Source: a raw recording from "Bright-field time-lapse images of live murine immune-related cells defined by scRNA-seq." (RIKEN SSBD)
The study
Single live mouse cells were filmed, then isolated by an automated cell picker and profiled by single-cell RNA sequencing, which gave each cell its type. One set covers three cell lines (T cell, leukemia, hematopoietic progenitor); the other covers primary blood CD4+ T, CD8+ T and B cells.

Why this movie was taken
It is one of many single-cell recordings in a collection pairing live images with sequencing-defined cell types; it was not selected for any event. This cell was typed as T cell line; the three lines were imaged as a mixture (inferred from the file name). Greyscale bright field, one focal plane, Nikon Ti2-E inverted microscope, 20x objective. There is no reporter: brightness is optical contrast and depends on focus. 30 frames, 1 min apart, 0 to 29 min. The field is a 32 x 32 µm crop, enlarged 4x (0.08 µm per pixel as shown; original 0.32 µm), with fixed contrast and no frames dropped or averaged. The crop appears re-centred on the cell in each frame (inferred), so travel across the dish cannot be read. No treatment, stimulus or control is recorded; medium, temperature and substrate are unknown.

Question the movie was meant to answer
What do the outline, size and internal bright-field texture of this cell look like over 29 min, and do they change?

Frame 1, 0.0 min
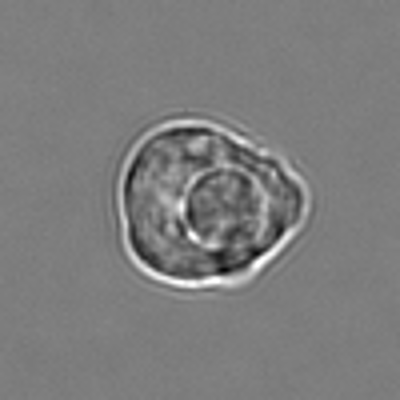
This is a single mouse T-line cell, a lymphoid cell that grows largely unattached. Its shape reflects a balance between the contractile actomyosin cortex beneath the plasma membrane, the pressure of the cytoplasm, and any local actin-driven or pressure-driven protrusion. Lymphocytes typically remodel this cortex within seconds to minutes, so one-minute sampling should catch slower shape changes but blur rapid blebbing. The recording asks how stable the outline, size and internal texture are in a cell whose identity was later read from its RNA; no stimulus is recorded.

At the start the cell is intact, with a continuous, sharply refracting boundary and a granular interior, and nothing suggests rupture. At about 15 by 13.5 µm, it is large enough for a proliferating line cell. It is asymmetric: a broad rounded body tapers to a blunt bulge at one end, with small irregularities along the adjoining flanks, so the cortex is probably locally weaker or protruding there. Whether this is a leading edge, a uropod or a bleb cannot be told without motion.

Inside, nearer the tapered end, lies a sharply bounded sphere about 7 µm across with mottled contents. It may be the nucleus, though lymphoid nuclei usually fill more of the cell; a large vacuole or an overlapping membrane bulge are alternatives that later frames may separate.

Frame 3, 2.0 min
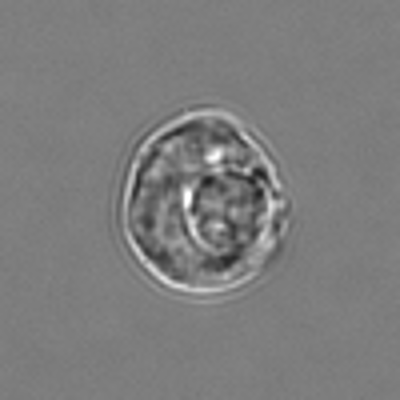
The cell has pulled in its blunt bulge and redistributed its cytoplasm without obvious swelling or collapse. Within the first minute the tapered end shortens into a compact, faceted outline. By 2 min the cell is longer across the former taper axis, about 13 by 15 µm, and a small ruffled patch of membrane remains near the old bulge. Actomyosin contraction beneath a protrusion could do this, leaving surplus membrane folded as the cortex closes in. Retraction this quick fits a bleb or short-lived lobe better than a stable uropod, but a loosely attached cell could also have rolled, tipping the bulge out of the focal plane.

The internal sphere persists, so a fleeting overlapping bleb is less likely. It turns slightly oval and now lies close to the ruffled edge, so it is deformable or seen from a new angle. Both a nucleus and a vacuole remain possible. Refractile granules around it also rearrange, through cytoplasmic movement, rotation or a focus shift.

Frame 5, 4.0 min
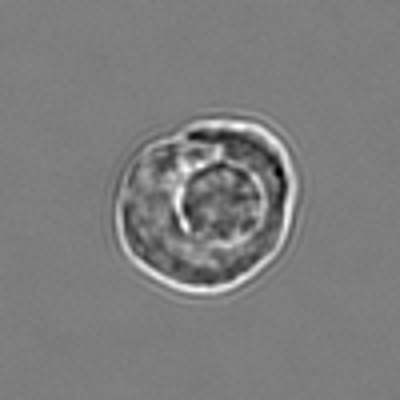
The cell keeps remodelling its cortex, and between 3 and 4 min it pushes out a broad, low lobe on the side where it had just retracted. By 3 min the ruffled remnant has smoothed away, and the internal sphere sits almost against that margin. A minute later a smooth band of cytoplasm 1 to 2 µm wide separates them, and the lobe ends in a sharp step in the outline. A locally weakened cortex yielding to cytoplasmic pressure would probably give this shape, although actin-driven spreading could too. The cell could also have rolled, bringing an existing fold into view.

The cell is now about 14 µm across in both directions, compared with 12.5 by 15 µm at 3 min, so redistribution explains the change without needing swelling. The sphere is round again and still about 7 µm wide. This constancy argues against a rapidly filling or emptying vacuole, but does not establish that it is the nucleus.

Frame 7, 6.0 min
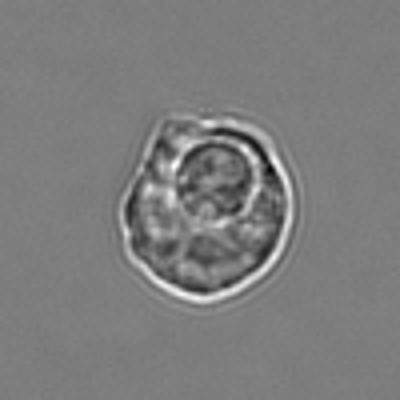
The cell shifts its protrusive activity along the cortex: the low lobe flattens and a pointed corner grows beside it. At 5 min the step bounding the lobe has blurred, and the neighbouring margin looks thin and ragged. By 6 min that margin has drawn out into an angular projection with a straight flank, and small dents mark the cortex further along. A ragged edge followed by a corner suits actin-driven ruffling, or membrane held by a small attachment, better than a smooth pressure-driven bleb. A roll or focus change could also have brought an existing fold into view.

The sphere stays round and about 7 µm wide but moves toward the lobed margin, leaving nearly 6 µm of cytoplasm behind it, compared with about 4 µm before. It therefore moves as a fairly stiff body, as a nucleus or tense vacuole would. Angular patches now appear in that cytoplasm, probably rearranged organelles or a newly focused layer. The cell is about 14 by 14.5 µm, so swelling is not evident.

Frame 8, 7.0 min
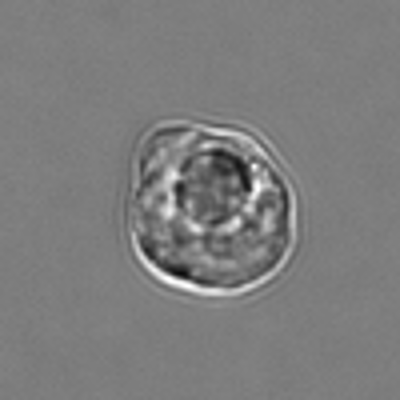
The cell rounds off its pointed corner within a minute, turning it into a broad, smooth shoulder as the straight flank beside it fills outward and the small dents further along disappear. Cytoplasm has probably been pressed into the projection as tension evened out along the cortex. This weakens the idea of a corner held by a lasting attachment, though a brief actin ruffle that relaxed, or a small roll, would still fit. A shallow notch remains where the shoulder meets the rest of the margin, with an oblique line running inward from it, probably a membrane fold. The outline is slightly more compact, about 13 by 14 µm, but one focal plane cannot show whether volume fell.

The sphere keeps roughly its size and place, while its continuous rim breaks into bright segments and compact refractile granules appear beside it. Organelles may have moved against its surface, but a focus shift or rotation could produce the same change, so its identity stays open.

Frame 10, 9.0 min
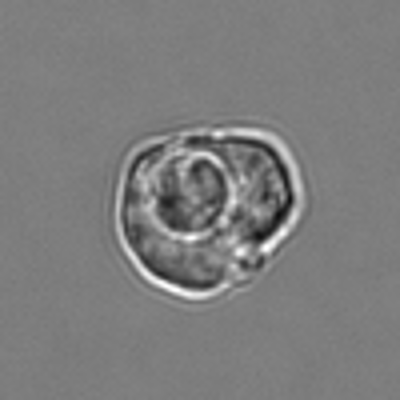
The cell redistributes its cytoplasm sideways and gathers a small crumpled patch of membrane at one margin. By 8 min the earlier shoulder has gone and blunt bulges sit on opposite flanks, one edged by a shallow dent. A minute later the flank beside that dent has filled into a broad lobe, while a notch about 2 µm wide, holding dark bead-like folds, lies between it and the main body. Local actomyosin contraction probably pinches the cortex there and presses cytoplasm into the lobe, leaving surplus membrane, much as at 2 min; a roll exposing an existing fold also fits. The cell measures about 15 by 13.5 µm, so swelling is not evident. A one-sided notch beside a single undivided sphere does not indicate cytokinesis.

The sphere keeps its approximate size, its rim is again nearly continuous, and a curved line now curls into it. This could be a nuclear indentation, favouring a nucleus over a simple vacuole, but an overlying membrane fold or the apparent focus shift could also produce it.

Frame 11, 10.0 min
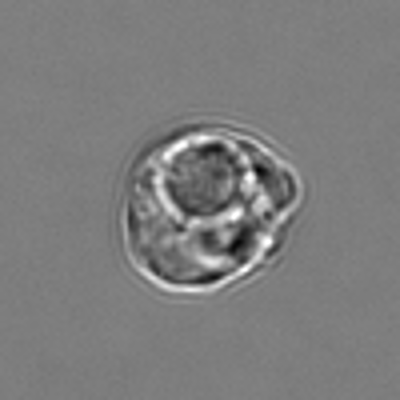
The cell draws in much of its broad side lobe, leaving a blunt projection about 3 µm across, while the notch beside it largely closes into a continuous margin. Cortical contraction around the lobe probably pressed cytoplasm back into the body, and a thin flap still outside the former notch could be surplus membrane left behind. The overall span stays near 14.5 by 13.5 µm, so the change looks like redistribution again, not obvious shrinkage.

The sphere now lies almost against the neighbouring margin. The curved line inside it has gone, which weakens the idea of a lasting nuclear indentation and favours a passing fold or a different view. Its rim is thicker and broken, its contents look more even, and dark patches with a curved bright band appear in the cytoplasm behind it. Organelles or folded membrane may have shifted there, but the cell outline also thins and fades near the sphere, so rotation or a focus change probably contributes.

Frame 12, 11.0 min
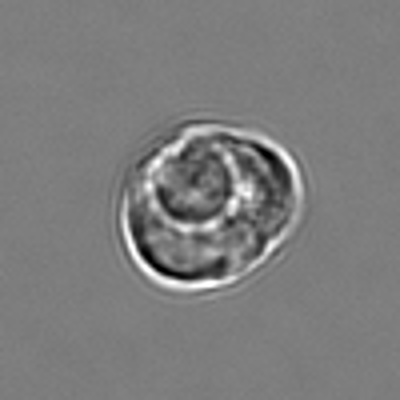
The cell fills its blunt projection out into a broad, smooth lobe within a minute. The concave flank beside the projection disappears, and so does the thin flap outside the former notch, so surplus membrane has probably been taken up as cytoplasm pressed outward. The new lobe contains granular material, and a faint arc runs parallel to its margin. The arc could be cortex left behind as membrane bulged forward, but an overlying fold is as likely. At about 15 by 13.5 µm, the cell again redistributes its contents without evident swelling.

On the far side, the margin over the sphere flattens and ends in a small step. The sphere's rim merges with the margin there, as if the cortex had drawn in against a stiff body. The sphere keeps its approximate size, and its contents are mottled again, so their evenness at 10 min was probably an effect of focus or orientation. Mottling would suit chromatin, but overlying cytoplasm could also produce it. The bright band behind the sphere has gone, which argues against a fixed structure.

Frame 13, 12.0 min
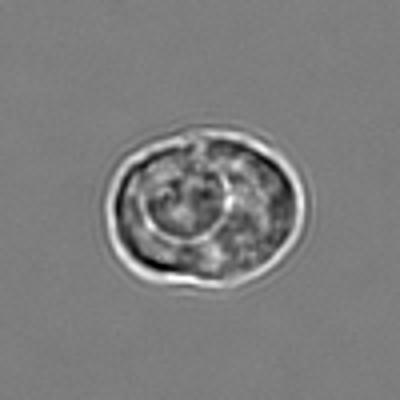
The cell fills the flattened margin over the sphere back out within a minute, becoming a smoother oval of about 16 by 12.5 µm. Where the cortex had lain against the sphere, 2 to 2.5 µm of cytoplasm now separates them, while the layer on the dented flank beyond the sphere thins by up to 1 µm, from about 4.5 µm. The projected area is nearly unchanged, so cytoplasm has probably been displaced around a sphere that keeps its width of about 7 µm; a roll could look similar.

The former step shrinks to a small break in the margin with a strand running inward, probably folded membrane not yet smoothed out. A shallow dent lies roughly opposite, but with one undivided sphere between them, these dents are not good evidence of a cleavage furrow.

The sphere's rim fades on the side nearest the break, and its contents resolve into dark patches. Chromatin or nucleoli could look like this, but the cytoplasm around the sphere is just as mottled, so cytoplasm seen above or below a vacuole would do so too. The patches do not settle its identity.

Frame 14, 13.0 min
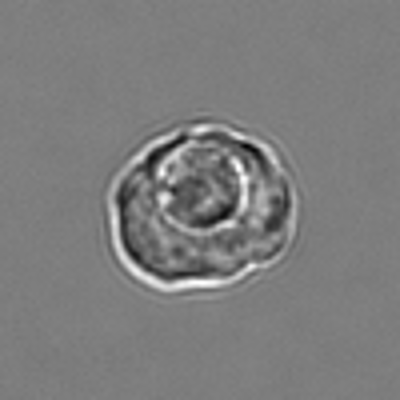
The cell loses its smooth oval within a minute. Its cortex now has several shallow dents, and a low lobe with a thin, faint edge lies on one flank, bounded by a small notch. Patchy actomyosin tension would probably scallop the margin like this and let cytoplasm push out between the tighter stretches, although a roll could bring existing folds into view. The span changes from about 16 by 12.5 to 15 by 13.5 µm with similar projected area, so the cell again changes shape without clear swelling.

The sphere shifts nearly 2 µm relative to the cell body, mostly along the former long axis toward the midline. The cytoplasm on its far side thins from nearly 6 to 4 µm and that behind it thickens from 2.5 to 3.5 µm, while the layer near the former break stays between 1 and 2 µm. It remains roughly 7 µm wide, so this glide along the margin suits a fairly stiff body moved by cytoplasmic flow or cell rotation. Its dark patches give way to a dark crescent along one edge, weakening their reading as chromatin or nucleoli. Bright granules beside the rim may be organelles, but changed focus or orientation could also explain them.

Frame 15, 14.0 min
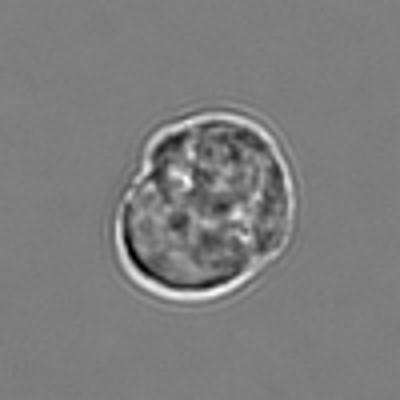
The cell smooths most of its scalloped cortex within a minute and gathers itself into two broad lobes, with a notch on the flank beside the sphere's former position and a shallower dent almost opposite. Actomyosin tension has probably evened out over the lobes but stayed higher, or left folded membrane, at the notch, where the outline is thin and broken. The span is about 14 by 15 µm, so cytoplasm has again moved without obvious swelling or shrinkage.

The sphere's continuous rim is no longer resolved, leaving mottled contents, scattered bright granules and perhaps a faint arc on one side. The cell's margin keeps the contrast it had a minute earlier, so a focus shift of the whole cell is unlikely. The sphere has more probably moved out of the focal plane as the cell turned, or is hidden by organelles. Nuclear envelope breakdown or vacuole collapse could also remove the rim, but a single frame cannot establish either. The paired dents resemble a waist, yet without visible chromosomes or separating nuclei they are weak evidence for cytokinesis.

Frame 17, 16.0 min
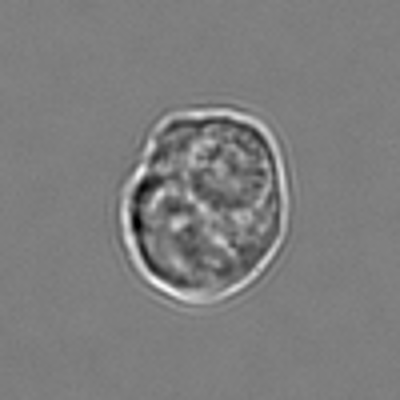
The cell draws its cortex in around the internal sphere, then lets that end broaden again, while the sphere itself stays intact. By 15 min the cell is pear-shaped, with the sphere filling the narrow end and crumpled, beaded membrane on both sides of it. Contraction there probably pressed cytoplasm into the broad end and left surplus membrane folded. By 16 min the narrow end has filled out into a blunt shoulder, leaving a small notch on one flank. The span goes from about 14 by 14.5 to 13.5 by 15.5 µm, so volume need not have changed.

The sphere's rim returns at 15 min, nearly complete and about 7 µm wide, so at 14 min the sphere was most likely out of the focal plane or covered; nuclear envelope breakdown or vacuole collapse now looks unlikely. The rim partly fades again by 16 min over contents no more mottled than the cytoplasm, which fits a nucleus or a vacuole with cytoplasm above or below it. The dent opposite the notch has smoothed away, further weakening cytokinesis. An oblique line now crosses the cytoplasm beside the sphere, probably a membrane fold or aligned organelles.

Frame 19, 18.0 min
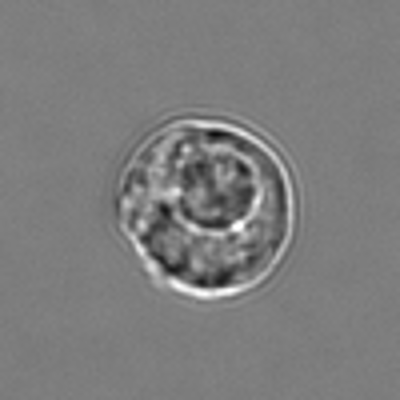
The cell rounds up over these two minutes, going from about 13.5 by 15.5 µm to nearly circular at about 14 µm. The notch flattens by 17 min while a blunt corner forms beside the sphere. By 18 min the corner has filled into a smooth arc, probably because cortical tension evened out and let cytoplasm redistribute. Rounding is incomplete: another flank is now flat with a small membrane tag outside it, and the neighbouring granule-rich margin is faint, probably thin or out of focus. A roll could contribute, and the sphere's intact rim gives no sign of mitotic rounding.

The sphere sharpens at 17 min and by 18 min has moved inward, with about 2 µm of cytoplasm where there was 1 µm or less. It stays round and about 7 µm wide while the cell changes shape, again behaving as a stiff body. Its mottling is no stronger than that of the surrounding cytoplasm, so it does not separate a nucleus from a vacuole. The oblique line has gone by 17 min, so it was a passing fold or organelle alignment, or one focal view of either.

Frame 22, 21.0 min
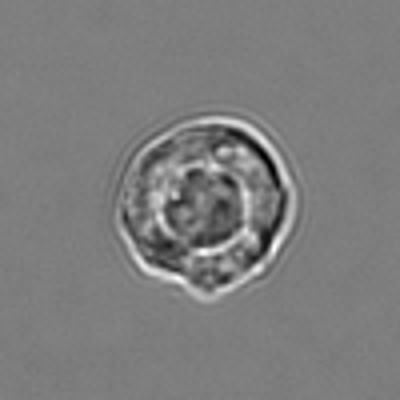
The cell does not hold its near-round shape. It remodels the cytoplasm-rich end away from the internal sphere every minute. By 19 min the flanks there have straightened into a blunt taper. By 20 min the taper fills back into a broad end, leaving a tiny membrane tag and a short line running inward. By 21 min one flank turns concave beside a small pointed nub. Actomyosin tension probably draws in the flanks, then lets cytoplasm refill them, with surplus membrane folding at the tip. Activity at a similar site for three frames could also mean a brief attachment or a rudimentary uropod, but the cell may be rotating. Its span stays about 14 by 14 to 15 µm, without evident swelling.

The sphere moves little until 20 min, then shifts between 1.5 and 2 µm to near the cell's centre, leaving about 3.5 µm of cytoplasm on both its former near and far sides. It stays round, about 7 µm wide, with a nearly continuous rim, which fits a nucleus or a tense vacuole equally well. Flow or a roll could have carried it.

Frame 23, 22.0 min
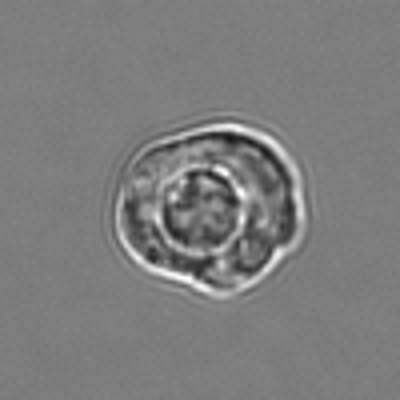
The cell blunts its pointed nub into a low lobe within a minute and moves the pinch to the next flank, where a small notch now undercuts a rounded shoulder. Cortical tension has probably eased around the nub and risen at the notch, pressing cytoplasm sideways: the layer between sphere and shoulder thickens from about 3.7 to 4.7 µm, while the opposite end flattens. The span goes from about 14 by 15 to 15 by 14 µm, without evident swelling. The nub's quick loss weakens the idea of a uropod or lasting attachment.

The sphere stays near the cell's centre, about 7 µm wide, as its rim becomes sharper and almost continuous, probably through better focus. A bright granule with a dark patch beside it keeps its place at the sphere's edge, so a large roll is less likely this minute and real cortical remodelling more so. A faint oval about 2 µm across appears near the notch, perhaps a vesicle or folded membrane.

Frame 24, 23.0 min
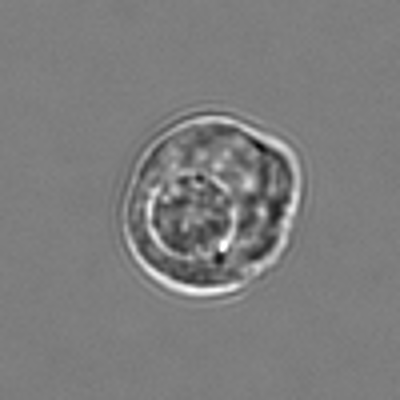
The cell draws in the lobe and notch it formed over the last two minutes, and most of its cortex relaxes into a smooth arc around the internal sphere. Where they had been, the margin is now straighter but beaded and faintly broken. This suits cortical contraction leaving surplus membrane crumpled at the retraction site, as at 2 and 15 min. Farther along, cytoplasm fills a blunt shoulder set off by a shallow concave stretch. The span goes from about 15 by 14 to 14 by 14 µm, a small change that one focal plane cannot establish as volume loss.

The sphere stays about 7 µm wide but shifts nearly 1 µm away from the crumpled flank, toward the smooth margin. Its rim breaks into arcs, and a very bright granule with a dark neighbour now sits at its edge facing that flank. This may be an organelle or a refractile droplet, newly arrived or rotated into focus. With the granule pattern rearranged, a roll is harder to exclude than last minute. The faint oval near the notch is no longer distinct, so a lasting vesicle is less likely.

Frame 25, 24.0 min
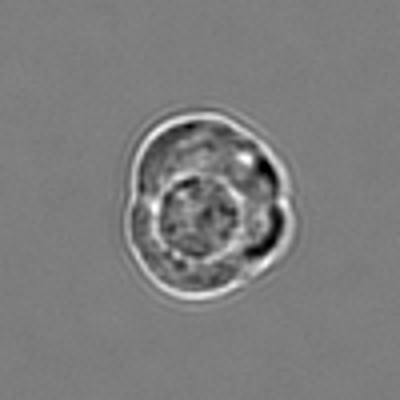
The cell remodels its cortex into lobes separated by two nearly opposite notches, and its shoulder withdraws. The crumpled flank from 23 min fills into a smooth, low lobe, bounded by one notch and a faint break in the margin. Actomyosin tension probably holds the notches in while cytoplasm presses outward between them, taking up the folded membrane. A dark crescent beneath the new lobe could mark organelle-poor cytoplasm, as in a bleb, but refraction at a sloping surface is as likely. The span goes from about 14 by 14 to 13 by 15 µm, without clear volume change.

The sphere remains single and about 7 µm wide, level with the notches, which argues against late cytokinesis. Its nearly continuous rim looks slightly angular. The dark patches inside are fainter than those in the cytoplasm and do not repeat the pattern of a minute earlier, so they are weak evidence for chromatin. The bright granule at its edge has gone and others appear elsewhere, including one beside a notch; they cannot be matched over one minute, so rotation or refocusing probably contributes.

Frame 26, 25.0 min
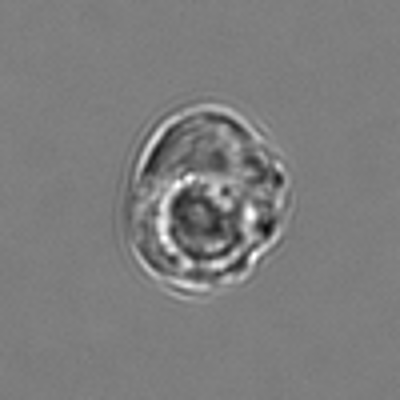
The cell pulls back the low lobe it had filled a minute earlier, crumpling that flank into a beaded margin with a small corner and a dent. In other blebbing cells, actomyosin reassembles beneath the bulged membrane and drags it in, leaving folds. Expansion and withdrawal within about two minutes suit that cycle here, though no cortex is visible directly. The dark crescent breaks into small patches as the lobe goes, which fits a bleb emptying or a sloping surface being lost.

Cytoplasm has probably been pressed toward the opposite, smooth-domed end, where the layer beyond the sphere thickens from about 5 to 5.5 µm. The span stays near 13 by 15 µm, so swelling is not evident.

The sphere remains about 7 µm wide, but its rim brightens on one side and dissolves beside granules on the other. The former notch opposite the crumpled flank fades with its margin, so tilt or refocusing contributes, and the distinct dark patches inside have merged, weakening their reading as chromatin.

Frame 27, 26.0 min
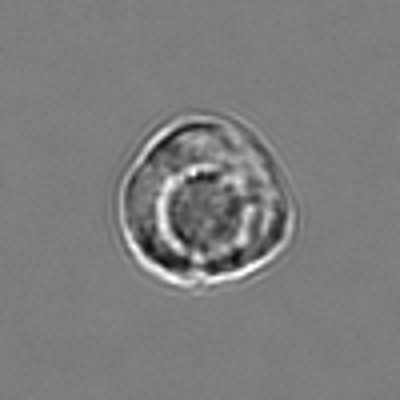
The cell relaxes its crumpled flank into a smooth, rounded shoulder and draws in the domed end opposite the notch described below. The span goes from about 13 by 15 to 14 by 13.5 µm with similar projected area. The layer beyond the sphere at the dome thins from about 5.5 to 4 µm while cytoplasm thickens on both flanks, so tension there has probably pushed it sideways.

Inside the refilled flank, a broken, beaded line runs roughly parallel to the new margin. Membrane may have lifted off the old crumpled cortex and left it behind, as in renewed blebbing; a fold above or below the focal plane could look the same. A small new notch sits where the sphere comes closest to the margin, probably a local pinch or fold.

The opposite flank's margin is sharp again, so its fading at 25 min was probably optical. The sphere stays single, with a clearer rim, but its contents have become more even than the cytoplasm around it, which leaves a vacuole as plausible as a nucleus; the one-sided notch is poor evidence of cleavage.

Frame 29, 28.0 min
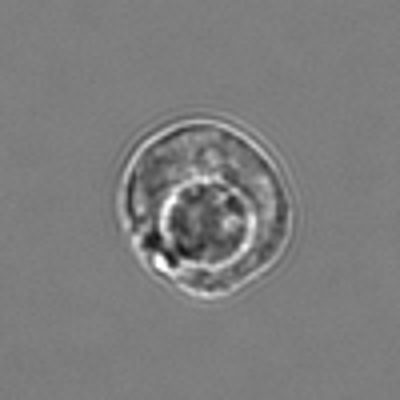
The cell irons out the pinch beside the internal sphere, then draws in its cortex at a new site on the adjoining flank. By 27 min the small notch has gone and the outline is broad and faceted, with blunt shoulders, about 14.5 by 14 µm. By 28 min most facets have relaxed into a smooth arc, about 13.5 by 14 µm, while that flank, across the cell from the one that crumpled at 25 min, becomes dented and broken around an intensely refractile spot paired with a dark patch. A similar pair appeared at the sphere's edge at 23 min, so this may be tightly folded membrane acting as a lens; a droplet or granule rotated into focus is also possible.

The beaded line inside the refilled flank has faded. Old cortex dismantled after blebbing would do this, but so would an out-of-focus fold.

The sphere stays single and about 7 µm wide, its rim now nearly complete around patches of the same strength as those in the cytoplasm. A nucleus and a vacuole under or over cytoplasm both remain possible.

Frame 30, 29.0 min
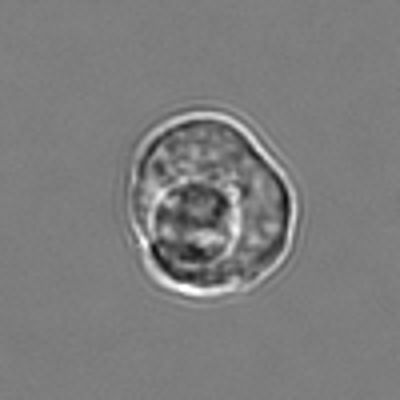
The cell fills its dented flank back out within a minute, forming a smooth low lobe that ends at a small notch beside the internal sphere. The intensely refractile spot and its dark partner vanish as the lobe forms, so tightly folded membrane taken up by bulging cytoplasm is now likelier than a lasting droplet, though rotation could hide one. A dark crescent lines the lobe, as at 24 min. On the far flank, the cortex flattens into a shallow concavity between dome and shoulder, probably under local tension. The span is about 13 by 14.5 µm, without evident swelling.

The sphere shifts toward the notch: cytoplasm there thins from about 3 to 1 µm and thickens opposite from about 3 to 4.4 µm. It stays about 7 µm wide, and its contents now show bold bright and dark patches, stronger than the cytoplasm's, in a pattern that does not match the previous minute. They may be chromatin or organelles lying over the sphere; whether it is a nucleus or a vacuole stays open.

Over 29 min, the cell repeatedly reshapes its cortex while its projected size stays similar and no division or rupture is seen.

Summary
This T-line cell keeps remodelling its cortex, probably through actomyosin. Contraction probably draws in one stretch, cytoplasm fills another, and surplus membrane crumples and is then taken up. No molecule is labelled, so this mechanism is inferred from shape.

The blunt bulge present at 0 min is withdrawn by 2 min. Lobes and corners then form and vanish, mostly within one to three minutes. A folded notch borders a side lobe at 9 min, and the cell becomes an oval of about 16 by 12.5 µm at 12 min. Paired dents at 14 min do not progress to division. The cell is nearly circular at 18 min, but renewed tapering, crumpling and lobes follow from 19 to 29 min.

A sphere about 7 µm wide wanders within the cytoplasm while nearly keeping its width and shape, so it behaves as a stiff or tense body. It may be a nucleus or a large vacuole; the movie does not decide. Its rim is lost at 14 min and back at 15 min while the cell's margin keeps its contrast, so the sphere probably left the focal plane or was covered. Rolling may contribute to many of the changes.

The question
The movie answers partly. The outline clearly changes: tapered at 0 min, lobed and notched at 9 min, bilobed at 14 min, nearly round at 18 min, crumpled on one flank at 23 and 25 min, faceted at 27 min, and domed with a low lobe at 29 min. Projected size shows no trend: area stays near 150 µm², varying by about 4%, with spans usually 13 to 15 µm and extremes of about 12.5 and 16 µm. One focal plane cannot establish constant volume. Internal texture changes from minute to minute, and the patches inside the sphere match no better between successive frames than between frames 10 min apart. Organelle movement cannot be separated from rotation or focus. No division or rupture is seen. One untreated cell cannot show what is typical of the type.

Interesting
1. The cell repeats bleb-like cycles: a lobe fills at 24 min and crumples at 25 min, and a dented flank at 28 min refills by 29 min. Blebs in other cells expand in 10 to 30 s and retract over 1 to 2 min [PMC4632591], so one-minute frames would miss their growth. This could be spontaneous cortical contractility, or a response to weak attachment or imaging stress. Confidence is moderate for shape cycling and low for cause. Film F-actin and myosin every second, with myosin inhibition and reduced light.

2. The sphere is within the 4 to 8 µm range reported for nuclei of resting lymphocytes but below the 8 to 15 µm of activated ones [PMC10193148], and if both bodies were spherical it would fill only about a tenth of this cell. Its contents are usually no more mottled than the cytoplasm. Of three other T-line cells, one holds a similar off-centre sphere of about 5 µm that comes and goes from view, and two show none. It could be a compact nucleus, a large vacuole or an engulfed body, and I would not choose between them. A live DNA dye, a membrane dye and z-stacks would decide, and would also separate movement from rolling.

3. Crumpling has no fixed site in the field: it lies on one side at 9, 23 and 25 min, but on the other at 28 min. This argues against a fixed attachment to the dish, but a stable pole on a turning cell would look the same. Confidence is low. Track surface beads and a uropod marker, and image the contact with the dish.

